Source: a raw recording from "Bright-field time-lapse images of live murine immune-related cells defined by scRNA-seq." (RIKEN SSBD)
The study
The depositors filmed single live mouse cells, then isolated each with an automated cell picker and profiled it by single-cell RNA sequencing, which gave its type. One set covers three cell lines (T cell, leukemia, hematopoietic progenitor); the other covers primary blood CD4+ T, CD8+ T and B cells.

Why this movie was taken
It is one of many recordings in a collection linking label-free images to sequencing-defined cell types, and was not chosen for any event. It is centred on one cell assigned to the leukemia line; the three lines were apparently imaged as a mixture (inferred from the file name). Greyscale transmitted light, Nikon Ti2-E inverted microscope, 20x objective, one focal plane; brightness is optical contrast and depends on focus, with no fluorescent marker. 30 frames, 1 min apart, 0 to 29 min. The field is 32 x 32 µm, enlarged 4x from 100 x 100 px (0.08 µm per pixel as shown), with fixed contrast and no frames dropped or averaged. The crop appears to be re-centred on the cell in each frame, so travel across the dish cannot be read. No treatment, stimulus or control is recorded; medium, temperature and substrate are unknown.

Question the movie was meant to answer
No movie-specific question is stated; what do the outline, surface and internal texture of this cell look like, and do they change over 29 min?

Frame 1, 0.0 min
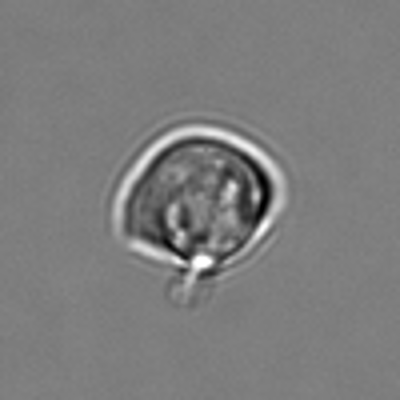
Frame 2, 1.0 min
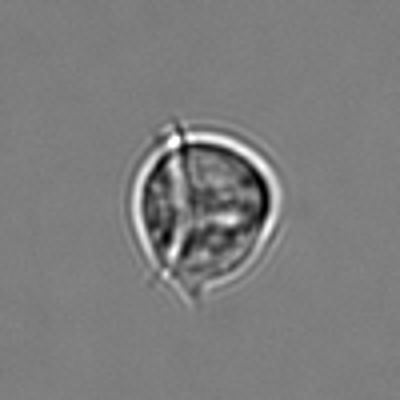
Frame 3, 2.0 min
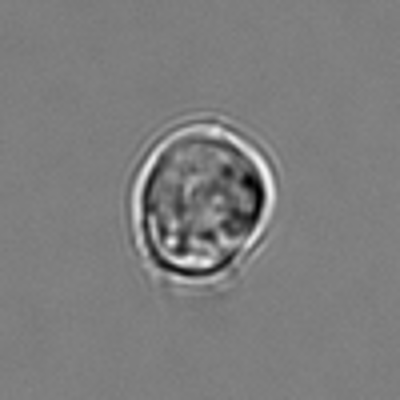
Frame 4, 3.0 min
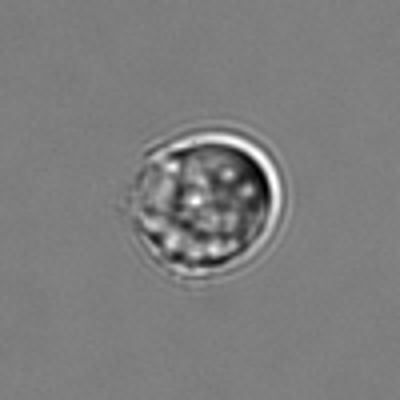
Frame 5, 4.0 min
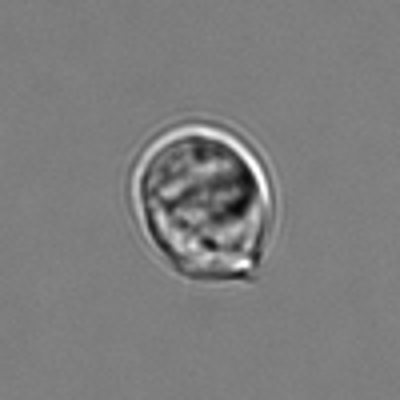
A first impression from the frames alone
A dark region under the dome-side membrane keeps roughly the same bearing for 0 to 7 min while the process pole stays in the opposite half. The notes treat the interior as redrawn almost every minute. Yet a dark region hugs the same side of the dome in every frame from 0 to 7 min, becoming a compact crescent at 5 min, a thick band at 6 min and a broad patch at 7 min. Over the same interval the knob, taper or pale end mostly stays in the opposite half. The body may therefore hardly turn in the plane for the first eight minutes, with one lasting polarity axis and shape changes superimposed on it. From 8 min the patch is lost, so a quiet phase may precede a mobile one. A directional illumination effect is the main rival, because the rim is often brighter on the same side.

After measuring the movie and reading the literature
Dark side of a cell holds its direction
In one mouse leukemia cell the largest dark zone stayed on the same side in 8 of 8 frames over seven minutes, but similar runs occur in other cells and dark zones go with a bright edge beside them, so the picture does not show whether this is a lasting internal structure or an optical effect of shape.

Tests that would settle the cause (beads in the same well, a second plate-12 cell, a z-stack, a nuclear dye) cannot be run on these data. Two tests that could be run went against a biological reading: the pole's early hold is not beyond chance when any window is allowed (p = 0.10), and comparable dark-side runs occur in 2 of 4 other measurable cells.

What is seen is real. In one leukemia-line cell that reshapes every minute, the largest dark region lies between 356 and 61 degrees in 8 of 8 frames from 0 to 7 min (R = 0.94), against R = 0.33 afterwards. Allowing any window, p = 0.002-0.016 by largest region and 0.037-0.085 by darkest point. The region is not lost abruptly: at 8 min it is still at 41 degrees, smaller and deeper. In the seven early frames with a clear pole it lies in the opposite half in 6-7 of 7 by largest region, 5 of 7 by darkest point.

What it means cannot be told. Interior texture outside the dark sector is not retained between frames (mean correlation 0.02), so turning of the body cannot be measured at one frame per minute.

The favoured explanation, about even odds, is optical: a thick rounded side gives a bright halo with a dark inner band. Rim and inner band are anti-correlated in 30 of 30 frames, and in 27-30 of 30 in each of four other cells. When the pole wanders later, the broad dark side is still opposite it in 15 of 20 frames. But the compact dark spot is not (darkest point 10 of 20; largest region 12-16 of 20), and deeper in, coupling to the rim is weak (r = -0.32). A real dense body therefore stays possible at about 30%.

Processing. Bicubic enlargement and fixed contrast cannot create a bearing that lasts minutes, but optical halos, one focal plane and directional illumination could; the rim favours one image side per plate. Re-centring hides travel, and bearings assume that crops were not rotated. Some pixels are clipped.

The record says nothing of this and no parent paper was found. Spontaneous polarity in leukemia cells is known (PMC7010256; PMC9763939), as are paired bright and dark signals from transparent objects (PMC3928359). What remains new is one measured run in one cell.

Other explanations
1. Real dense structure (nucleus, organelle cluster, vacuole) held on one side (about 30%). For: inset patch at 5-7 min, weak deep coupling, slow drift in bearing, region-based p = 0.002-0.016. Against: its form changes every minute; outside the 335-85 deg sector interior texture is not retained (mean pairwise correlation 0.019). Needed: nuclear dye or z-stack; cannot be run.
2. Directional illumination or meniscus (about 12% as main cause; likely contributor). For: the rim is brighter on one image side through whole movies, differing by plate (main 122 deg, R 0.52; plate14_79 214 deg, R 0.72; plate3_37 138 deg, R 0.64). Against: the dark side leaves its bearing after 8 min. Needed: beads or plate-12 neighbours; not available.
3. Chance run picked by eye (about 8%). Any-window p = 0.002-0.085 across measures, and 2 of 4 other cells also give runs, so runs are common.
4. Body not turning in the plane, as the reader proposed: untestable here. Interior correlation is low (lag-1 0.16, all pairs 0.09), and best-rotation matching is no better for neighbours (0.31) than for distant frames (0.28). A synthetic 20 deg rotation was recovered (r = 1.00), so the method works only while texture survives.

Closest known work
Nearest: PMC7010256 (opened at search words): 10-38% of cultured human CLL cells polarise spontaneously with leading edge and uropod, filmed every 110 s. Same: spontaneous front-rear shape in leukemia cells. Differs: human primary cells; no dark-region bearing in the passages read.
PMC9763939 (opened at search words): bright-field migration of four human B leukemia/lymphoma lines, some steadily polarised, others protruding and oscillating on the spot; endocytic vesicles collect in the uropod. Differs: human, mostly confined, labelled vesicles.
PMC3928359 (opened at search words): transparent objects in bright field give positive and negative intensities that change sign with defocus. Same: optical basis. Differs: beads, microtubules, bacteria.
PMC4328143 (abstract only): invariant polarised stable-bleb cells; zebrafish progenitors.
Left as new: only the measured bearing run in one unlabelled mouse cell, with no established biological meaning.

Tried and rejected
Longest-radius taper bearing: noisy on a nearly round cell (R 0.52, p = 0.10), replaced by poles called by eye. Inner-band minimum alone: jumps to a competing spot at frame 6. Best-rotation interior matching: uninformative. plate16_84 excluded for shape. My first draft attributed the frames 1-8 figures of plate2_2 to plate9_66 and counted 0 of 4 repeats; a check with the largest-region measure corrects this to 2 of 4. Literature searches on polarity and optics gave no report of this feature.

